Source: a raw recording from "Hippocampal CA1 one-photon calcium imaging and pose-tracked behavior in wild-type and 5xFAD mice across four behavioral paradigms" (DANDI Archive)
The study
The authors collected 201 sessions from 47 mice in three open-field paradigms and a contextual fear task, to ask how CA1 cells represent place, movement, objects and context across days, genotypes and treatments.

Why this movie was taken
It is one of many sessions, not chosen for its content. Mouse H03 (wild-type male, 7 months) freely explores a round 98 cm arena with black, white and striped floor sectors, a week after a session on a plain floor. GCaMP6s in dorsal CA1, seen through a GRIN lens, brightens as calcium rises. Left: fluorescence, fixed contrast. Right: local rise above each pixel's 30th percentile, diffuse background removed (black 0, white +16.2%), so field-wide changes show only on the left. The clip is 59.43 s, starting 510 s into the session; 178 frames, each averaging 10 raw frames (about 0.33 s), so fast events blur. Pixels 2.53 µm; rigid motion correction; lossy compression leaves blocky texture. The mouse is not shown. Rearing is scored at 19.9-20.7, 28.8-29.9, 37.2-38.0 and 38.8-39.4 s; centre-zone visits at 16.9-22.8 s and several times from 39.5 to 54.2 s; mean speed is highest (14-27 cm/s) at about 44-54 s.

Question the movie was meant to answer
Which CA1 cells are active, when, and is their activity related to the animal's position, speed or rearing?

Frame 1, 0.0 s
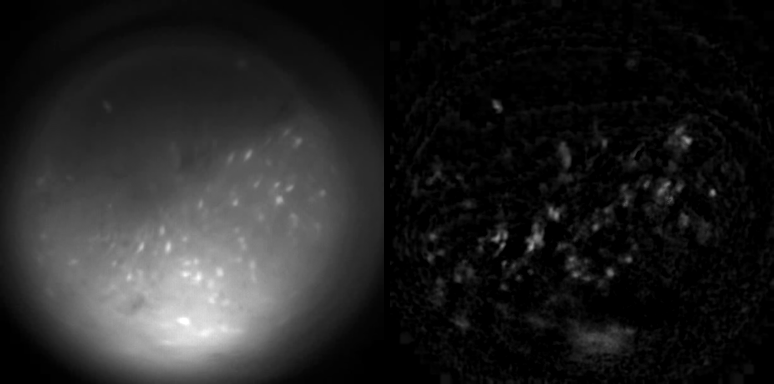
Dorsal CA1 is the hippocampus's main output layer, and its pyramidal cells integrate CA3 and entorhinal input under the control of local interneurons. In other recordings, many of these cells fire as place cells, in bursts when the animal crosses a particular part of an environment, while most stay quiet at any moment. Spikes open voltage-gated calcium channels, and GCaMP6s reports the calcium that enters, rising over tenths of a second and fading over a second or more, so brightness follows recent firing rather than single spikes. The session asks which cells become active as the mouse explores a newly sectored floor, and whether their timing follows position, speed or rearing.

At the start, the visible somata, probably mostly pyramidal cells, lie in an oblique band across the lens field. Many are bright in raw fluorescence, but that also reflects indicator expression and focus. Against their own baselines, only scattered cells and small clusters in the band are modestly raised, plus one isolated cell in the otherwise dark tissue beyond it. This fits sparse activity, though some of it may be decay from earlier firing or slight residual motion. The broad glow near the lower edge is too diffuse to assign to single cells and is probably out-of-focus somata or neuropil.

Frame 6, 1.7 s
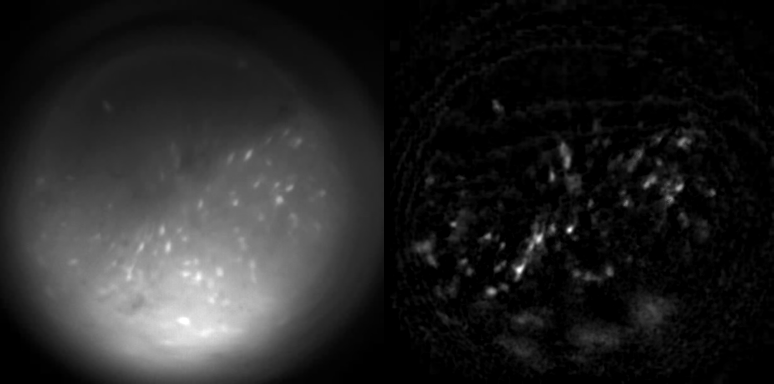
A handful of CA1 cells fire in succession rather than together, as expected of a sparse code in which each cell has its own trigger. A soma on the dark-side margin of the band jumps up at 0.7 s, then fades over the next second, a fast rise and slow decay typical of a brief burst read through GCaMP6s. A second soma within the band climbs from 0.3 s and stays raised, suggesting longer firing or slower calcium clearance. A cell in the central cluster brightens by 1.0 s. At 1.7 s another soma lights up with a streak running back toward that cluster, probably its dendrite, though overlapping neighbours could look similar; a further soma brightens beside it.

Slight motion is possible, as lens-edge rings strengthen, but it would not easily produce these isolated, staggered onsets. No rearing or centre visit is scored here, so neither explains this activity; place or speed tuning remains untested.

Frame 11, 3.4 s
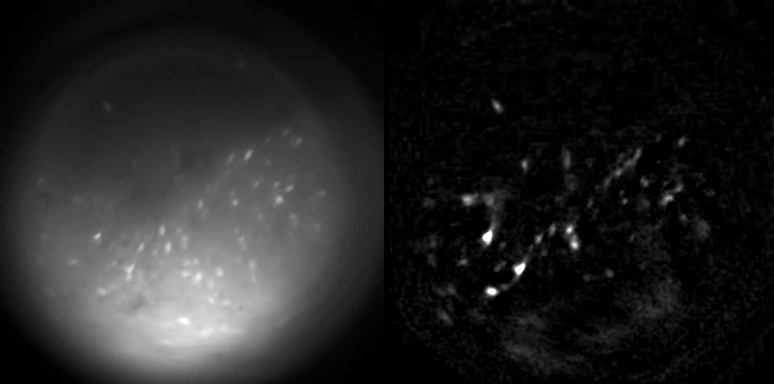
Several CA1 cells in the part of the band nearest the central cluster fire, and new ones join in sequence. The soma with the streak and its neighbour brighten for about a second, peak near 2.7 s and are already dimming in raw fluorescence by 3.0-3.4 s. That fits a train of spikes lasting roughly a second, followed by slow calcium clearance and GCaMP6s decay. By 3.4 s the streak has lost about 60% of its peak signal and its soma less than 20%. That fits a dendrite, whose small volume usually clears calcium faster, although fading neighbours could look the same.

A third soma, on the band's dark margin, climbs from 2.0 s until it stands out in raw fluorescence. From 3.0 s a process appears to rise from it toward the dark tissue, where a diffuse patch and a spot beside it also brighten. These could be its dendrite, possibly invaded by back-propagating spikes, or separate out-of-focus cells. In the central cluster, one cell dims and re-brightens as a neighbour switches on.

Many fainter spots dim as the edge rings weaken, so some were probably motion. No scored rearing or centre visit accompanies this recruitment.

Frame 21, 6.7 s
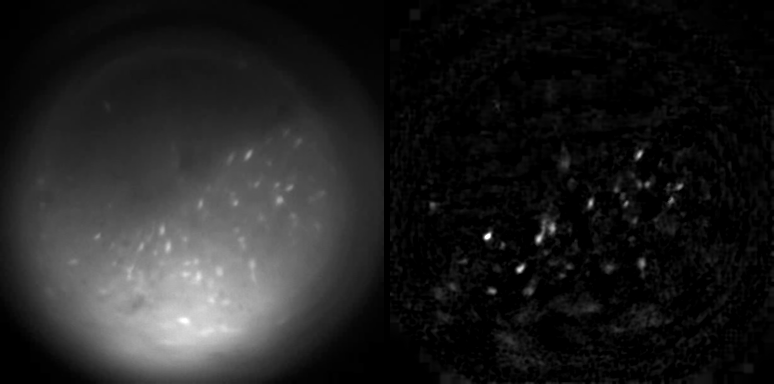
The cells that dominated the last few seconds are winding down. The soma with the streak and its neighbour have dimmed smoothly since about 3 s, the streak-bearing soma with a time constant of about 3 s. The dark-margin soma follows, losing half its peak signal by about 6 s. Such declines suggest that firing has slowed or stopped while calcium is pumped out and GCaMP6s releases it, though a few late spikes could be prolonging them. The process and patch beside the dark-margin soma mostly vanish by 4.0-4.4 s while the soma keeps most of its signal. That fits faster dendritic clearance, but separate cells or neuropil could do the same.

Activity passes to other cells. In the central cluster, one cell peaks near 5.0 s as the earlier pair fades, and by 6.7 s an adjacent soma has switched on. Toward the far end of the band, several cells rise modestly by 5.0-5.7 s; the lens-edge rings return then, so motion may contribute. The isolated cell in the dark tissue fades nearly to baseline. This turnover, without scored rearing or centre visits, could reflect changing position, but cannot show it.

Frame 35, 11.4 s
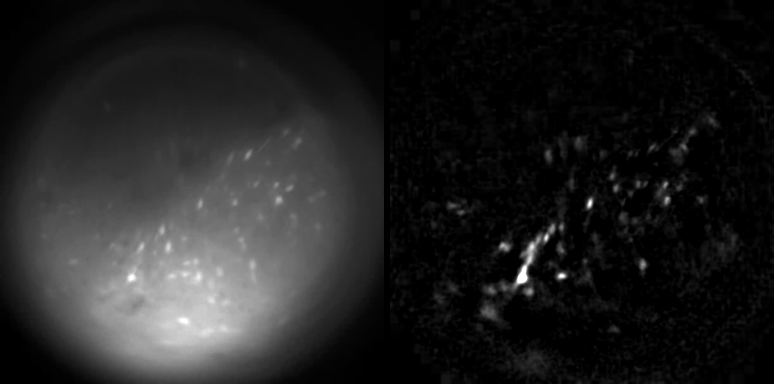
One CA1 cell fires strongly after a lull, and calcium rises along what is probably its dendrite as well as in its soma. Between 10.7 and 11.4 s this soma brightens sharply even in raw fluorescence, along with a streak reaching toward the central cluster. It lies about 20 µm from the earlier streak-bearing soma, on the side away from the cluster, so it is a separate neighbouring cell whose process takes a similar course. The shared onset strengthens the dendrite reading: a spike burst could back-propagate and open dendritic calcium channels, perhaps with a dendritic plateau, which this imaging cannot resolve. The cluster end of the streak overlaps cells already active.

Before this, the dark-margin soma bright at 6.7 s fades by about 9 s, while activity in the central pair shifts from one cell to its neighbour. A diffuse patch comes and goes around 7.4-8.4 s, probably out-of-focus tissue. Farther along the band, one soma stays raised throughout, suggesting sustained firing. Another compact cell switches on at 11.4 s. No rearing or centre visit is scored here.

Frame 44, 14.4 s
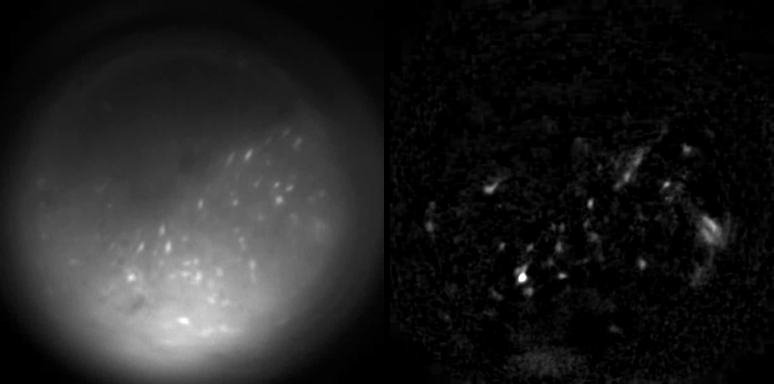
The streak-bearing cell is winding down from its burst, and calcium clears from its process before its soma. The streak thins steadily from 11.4 to 13.4 s and leaves only a stub by 14.4 s, while the soma remains the brightest cell. This again fits faster clearance from a thin dendrite, though late spikes could be sustaining the soma. As it fades, the streak's cluster end breaks into separate spots, so that part probably includes neighbouring cells rather than one continuous dendrite. The compact cell and the long-active soma farther along the band also decline.

Meanwhile, activity appears elsewhere. At the lens margin beyond the band, a broad, striated patch builds from about 13.4 s. It is too large for one soma, so it is probably out-of-focus dendrites, axons or neuropil, although focus shift cannot be excluded. By 14.1 s, a fuzzy streak in the far band and an isolated, soma-like spot across the dark tissue also brighten. No scored rearing or centre visit coincides with this shift.

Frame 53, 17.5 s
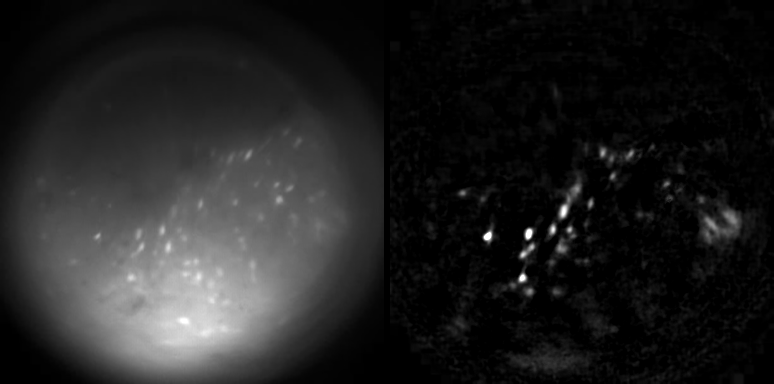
Two CA1 cells burst almost together, and then the activity spreads to a new group. Between 14.8 and 15.4 s, one soma on the dark margin and another at the band's edge brighten sharply, each with a process. The dark-margin soma occupies the same spot, to within about 1 µm, as the one bright at 2-8 s, so one cell has probably burst twice, about 13 s apart. The band-edge cell appears to have processes on opposite sides, as a pyramidal cell with apical and basal dendrites might. Both cells' processes dim over the next second or two while the somata stay bright, again fitting faster dendritic clearance. The near-shared onset could reflect common input, but the dark-margin cell fired earlier without its partner, so the two are not locked together.

By 17.5 s, a third soma brightens with a streak toward the far band, alongside smaller neighbours and a pair of spots beside the band-edge cell. The streaks' similar slant fits aligned dendrites. The streak-bearing soma of 11.4 s is still raised six seconds after its burst, declining more slowly than most cells here, probably through further spikes.

The centre visit begins at 16.9 s, after the first pair fires but near this later recruitment; one entry cannot establish place tuning.

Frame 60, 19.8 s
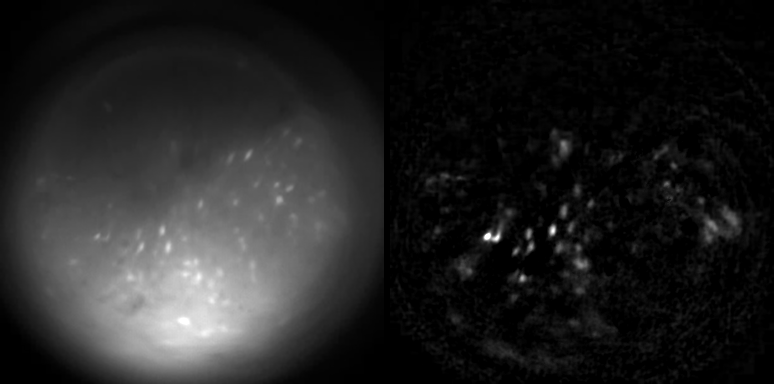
The group recruited around the centre entry is falling silent although the mouse is still in the centre zone, so being there is not enough to keep these cells firing. The third soma and its streak dim steadily from 17.8 s, as do the band-edge burst cell and most smaller neighbours, while the far-band cells sink close to baseline by about 18.8 s. Place fields smaller than the zone could produce this turnover, as could speed or other inputs.

The dark-margin burst cell stays bright about five seconds after its onset, longer than GCaMP6s decay alone would readily explain, so it is probably still spiking. Beside it, a second cell shows a faint rise from 19.1 s, then brightens sharply at 19.8 s with a process slanting like the others, probably a burst reaching its dendrite. Diffuse patches also rise nearby and in the dark tissue; the edge rings return, so motion may contribute to those. Rearing is scored from 19.9 s, too close to this frame's averaging window to order the two, and one coincidence cannot link them.

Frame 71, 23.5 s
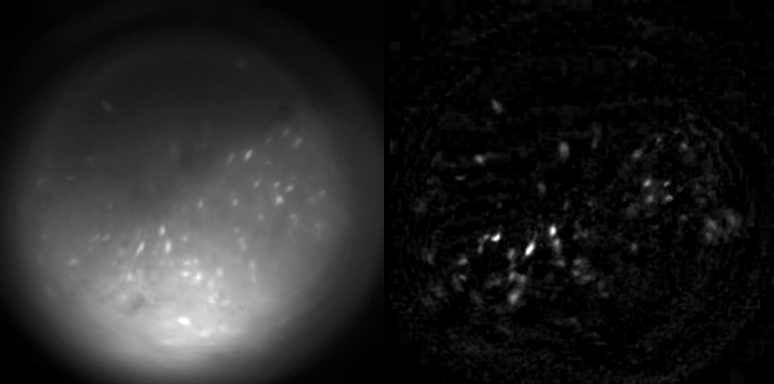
CA1 activity passes from the dark-margin pair to other cells as the mouse leaves the centre zone. The second cell of the pair peaks around 20.1 s, as the rear begins, with its process fully lit. By 21.5-21.8 s the process has lost more than half its signal while the soma keeps most of its own, repeating the faster dendritic clearance. Its partner, declining in raw fluorescence for several seconds, is no longer prominent after about 21.5 s. The second cell's faint rise preceded the scored rear and its signal outlasts it, so rearing alone is a poor explanation, though it could have added spikes.

Within the band, an elongated soma stays low until a faint rise at 22.2 s, then brightens steeply between 22.8 and 23.5 s, when it is among the brightest, suggesting a few early spikes followed by a burst. Its faint rise precedes the exit from the centre zone and striped sector at 22.8 s, but the steep part follows that exit, so a link with changing position is possible. By 23.5 s, spots beyond it, far-band cells and the isolated dark-tissue cell also brighten; edge rings strengthen, so motion may exaggerate the fainter ones.

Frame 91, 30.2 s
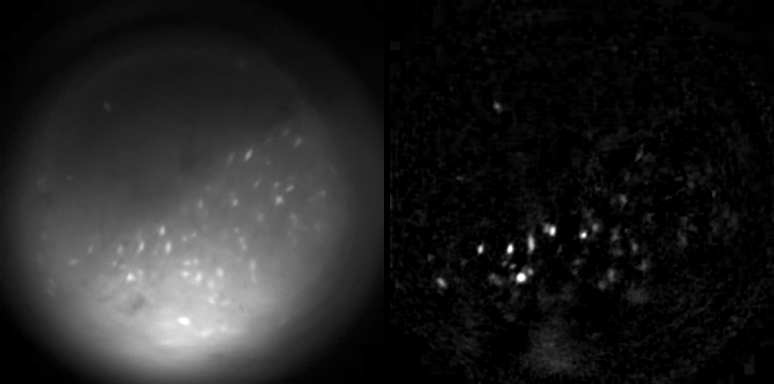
CA1 activity passes cell by cell along the band, and the cells active before this rear differ from the one that joins near it. The dark-margin pair falls silent by about 26 s and stays dim through the rear at 28.8-29.9 s. The second cell of that pair, which burst around the first rear, therefore does not repeat, weakening a simple rearing explanation.

Two compact somata near that margin take over before the rear. One is up by 26.5 s and strengthens to 28.2 s. The other jumps from near baseline to very bright between 26.9 and 27.5 s with a thin process that is almost gone by 28.5 s while the soma keeps most of its signal, again fitting quick dendritic clearance. A round soma deeper in the band then brightens sharply between 28.5 and 29.2 s, too close to the rear's start to order the two, and stays bright at 30.2 s. It lies within about 3 µm of the cell that burst at 11.4 s, so the same cell is probably firing again, though no process lights up and an overlapping neighbour is possible. Since that first burst came without a rear, rearing is not needed to drive it.

Meanwhile the elongated soma slowly fades, while a band-edge soma remains bright for nearly seven seconds, probably through repeated spiking. Far-band cells rise modestly around 27-29 s, then sink, and the isolated dark-tissue cell weakens. By 30.2 s another band soma has switched on.

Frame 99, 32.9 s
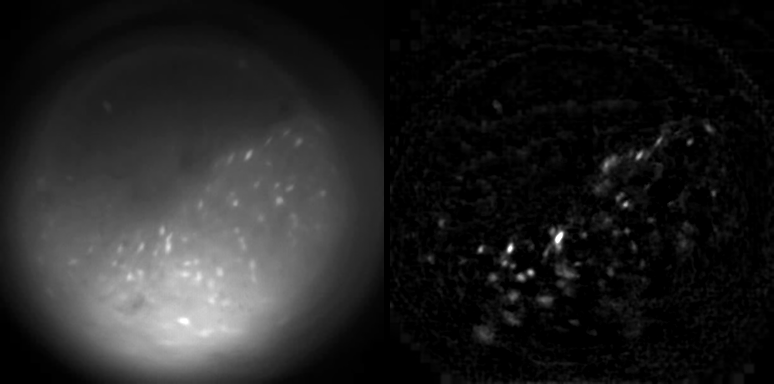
One CA1 cell bursts strongly while the cells recruited around the last rear wind down. Between 31.9 and 32.6 s, a soma beside the fading band-edge cell brightens sharply, even in raw fluorescence. Fine processes extend from both its ends, probably dendrites reached by back-propagating spikes; by 32.9 s they have dimmed slightly while the soma stays bright. The round soma that lit up near the rear fades from about 31.2 s. Of the two compact cells near the dark margin, one stays bright to about 31.9 s and then sinks, whereas the other dims and re-brightens by 32.9 s, suggesting renewed firing.

Three neighbouring far-band spots rise together by 31.2 s, stay up to 31.9 s and then separate, leaving mainly one. Shared input could do this, but their similar shape and spacing, with edge rings and broad ripples appearing by 31.9 s, leave tissue motion or focus shift possible. No rear or centre visit accompanies the new burst.

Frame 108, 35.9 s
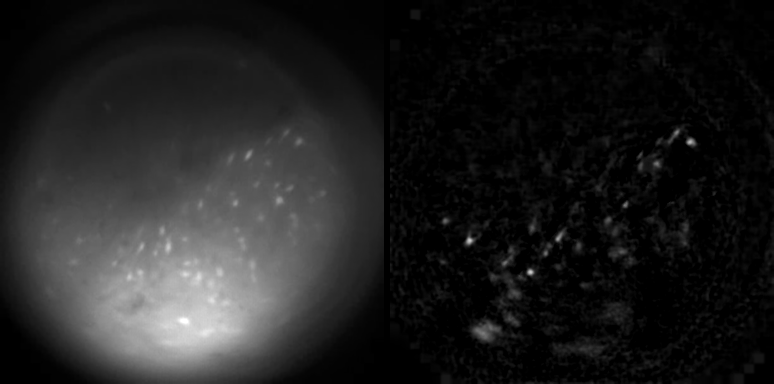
CA1 activity thins out here as the recent burst cell winds down and only a few others take a turn. The burst cell's soma declines smoothly from 32.9 s and is faint by 35.9 s, as expected when spiking stops and calcium is cleared. The trail toward the band's interior does not vanish first: by 34.2 s it is a row of spots that fades along with the soma. That part may therefore include neighbouring cells, so my dendrite reading of it now looks less secure.

A soma farther along the band is up by 33.6 s, peaks around 33.9-34.2 s and is nearly gone by 35.9 s, probably a brief burst. A compact soma deeper in the band stays bright throughout while its neighbour fades, suggesting continued spiking.

By 35.6-35.9 s a different dark-margin soma switches on, more than a second before the next scored rear, so that rear did not trigger it. Diffuse far-band patches fade as the ripples disappear, so motion or focus may explain part of that loss.

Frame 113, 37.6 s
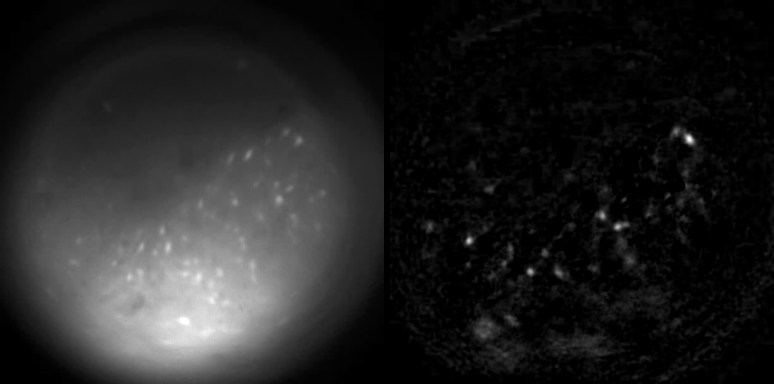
Several CA1 cells take turns firing as this rear approaches, and most start before it, so rearing does not explain their onset. A soma deep in the band jumps up by 36.3 s, with a diffuse patch beside it that is probably neuropil or out-of-focus cells. Another, near the long-active compact cell, switches on by 36.6 s. At the band's far tip, a soma climbs over about a second to become the brightest cell by 37.3 s, suggesting accumulating spikes, while most of its neighbours fade. A brief riser near the dark margin peaks at 36.3-36.6 s and is nearly gone by 37.3 s.

The compact cell and the recent dark-margin recruit stay raised, probably through further spikes, whereas an elongated soma thins into a faint streak.

Only one clear newcomer, beside the deep-band soma, first appears at 37.6 s, after the rear began at 37.2 s. That timing allows a rearing response, but ripples have returned and one coincidence cannot show it.

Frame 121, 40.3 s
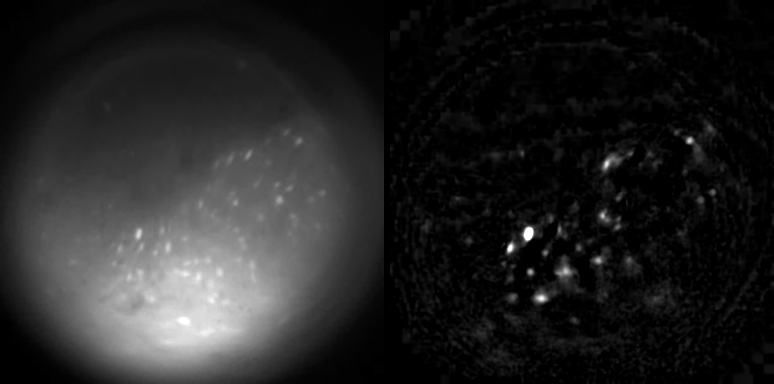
One CA1 cell at the band's dark edge fires the strongest burst so far, and calcium lights up its dendrites as well as its soma. It is only modestly raised at 37.9 s but intensely bright by 38.6 s, even in raw fluorescence. It sits within about 1 µm of the band-edge soma that burst at 14.8-15.4 s and shows the same pair of opposite processes, so one cell has almost certainly burst twice, about 23 s apart. This time the dark-margin cell that accompanied it stays silent, so the two can fire independently. A thick process runs toward the far band, with a thinner one opposite and short spurs at the soma, the clearest sign yet of a pyramidal cell with invaded dendrites. The processes fall to half their peak by 40.0 s and about a third by 40.3 s, while the soma still keeps about 70%, again fitting faster dendritic clearance. The onset comes as the first scored rear ends and before the second, so the second did not trigger it; a link to the first is possible, but the earlier burst came without a rear.

A neighbouring soma then climbs from 39.3 s, at the site of a compact cell that was active from 27 s, while the earlier dark-margin recruit and far-tip cell fade. By 40.0-40.3 s several more band cells brighten, near the centre visits starting at 39.5 s, but strong edge rings mean motion may inflate the fainter ones.

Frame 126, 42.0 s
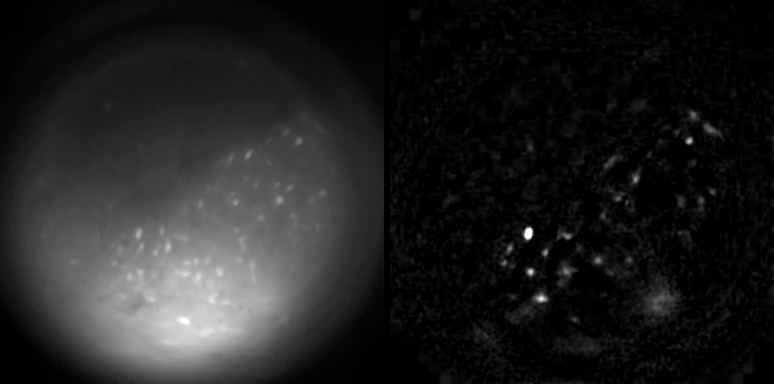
The strongest burst cell at the dark margin is slowly clearing its calcium. Its soma stays near the top of the display range over three seconds after onset, but dims in raw fluorescence. Slow GCaMP6s decay from such a large peak could explain much of this, so continued spiking is not required. Its neighbour, which climbed from 39.3 s, sinks within about a second, suggesting a shorter burst.

Few clear recruits replace them. A mid-band soma switches on by 41.6 s, and a small forked signal beside the burst cell strengthens from 41.3 s, perhaps a dendrite or overlapping neighbours. At the far tip, a fuzzy patch brightens by 41.0 s. A much broader glow builds deeper in the tissue from 40.6 s, too diffuse for one in-focus soma and probably neuropil or out-of-focus cells.

The other band cells mostly dim as the edge rings fade, so motion probably inflated some earlier. Repeated centre visits are scored in this period, but this turnover cannot be assigned to one.

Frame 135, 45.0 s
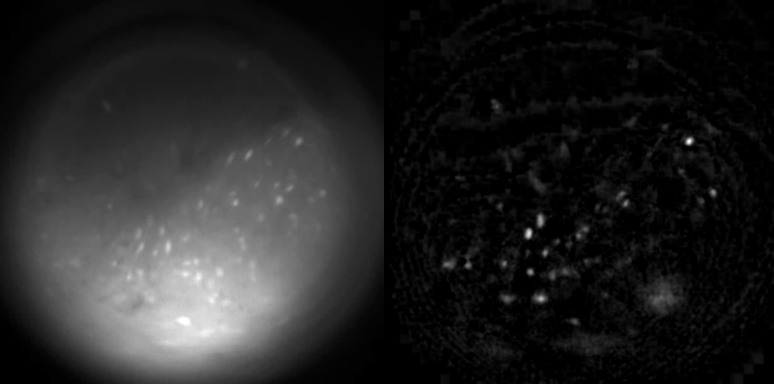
CA1 activity is handed over near the dark margin as the mouse starts to run faster, without a general surge in firing. The strong burst cell keeps declining smoothly, with a time constant of about 3 s, and by 45.0 s is little brighter than its neighbour, about seven seconds after its onset. The absence of any re-brightening fits slow calcium clearance, though occasional spikes could prolong it. The neighbour appears faintly at 43.3-43.7 s and climbs over about a second, suggesting accumulating spikes. Its rise starts as the mouse is scored entering the striped floor sector (43.5-44.7 s), which fits a response to place or floor but is only one crossing.

Farther along the band, an elongated soma peaks near 43.0 s and mostly fades within a second, probably after a short burst; it had also brightened briefly at 40.0-40.6 s. A far-tip soma strengthens slightly by 44.3 s. Several compact band somata stay raised throughout, suggesting continued firing.

An outlying signal also rises from 43.0-43.6 s, before the fastest period begins near 44 s, so neither it nor the neighbour is clearly driven by speed. By 45.0 s, strong rings and ripples suggest running-related motion, making the newest faint spots uncertain.

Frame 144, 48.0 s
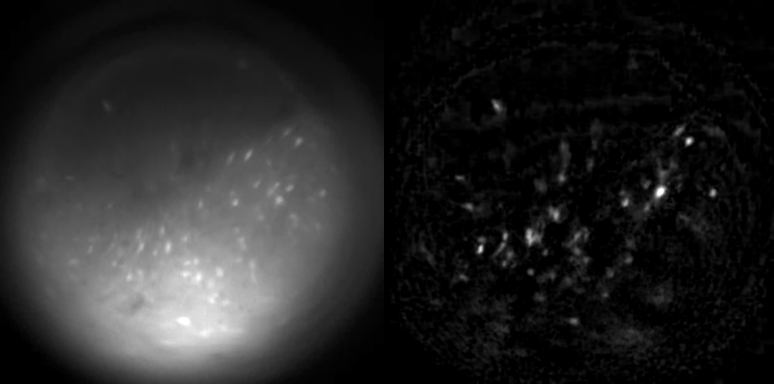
CA1 shifts from a few lingering cells to a new group about three seconds into the fast run, so running speed did not simply switch these cells on together. The dark-margin pair fades after 45.7 s, and the strong burst cell's decline is nearly complete by 46.7 s. A far-band soma is faintly raised by 46.3 s, clearer at 47.0 s and very bright by 47.3-47.7 s, with processes on opposite sides along the usual slant. Its steep rise coincides with a scored visit to a black floor sector at 47.0-47.7 s, within a centre-zone visit. That is how a place-field crossing could look, with a few early spikes growing into a burst that reaches the dendrites, but the rise begins before the sector entry and one crossing cannot establish tuning.

Around the central cluster and dark margin, several somata and curved streaks appear between 47.0 and 47.7 s. Shared input could recruit them, but their irregular shapes and simultaneous onset during running make tissue or focus shift a strong alternative.

The far-tip soma stays bright throughout at a nearly constant level, suggesting continued firing, and the isolated dark-tissue cell strengthens. The deep diffuse glow fades, so it did not follow speed.

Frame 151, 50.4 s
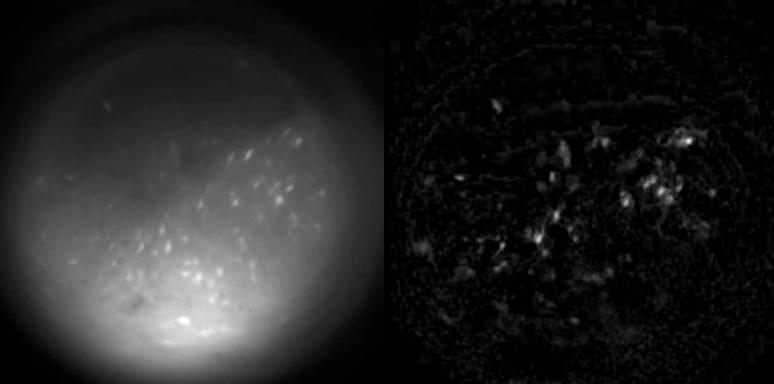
CA1 activity moves on during sustained running: the far-band burst cell winds down while other cells take brief turns. The burst cell's processes fade before its soma, which stays bright to about 49.0 s, dims clearly by 49.7 s and by 50.4 s is only one of several modestly raised neighbours. This fits firing that slowed or stopped while the mouse kept running, so high speed alone does not sustain it. Some neighbours rose before it faded, and shared input or tissue motion could contribute.

Near the central cluster, a soma brightens sharply between 49.0 and 49.7 s with a short process, then dims as an adjacent soma strengthens by 50.4 s. This handover could reflect successive place fields, but the path is not shown. The cluster's curved streaks and nearby patchy signals mostly weaken as the edge rings subside, which keeps motion or focus shift a likely contributor. The far-tip soma remains raised, probably through continued spiking.

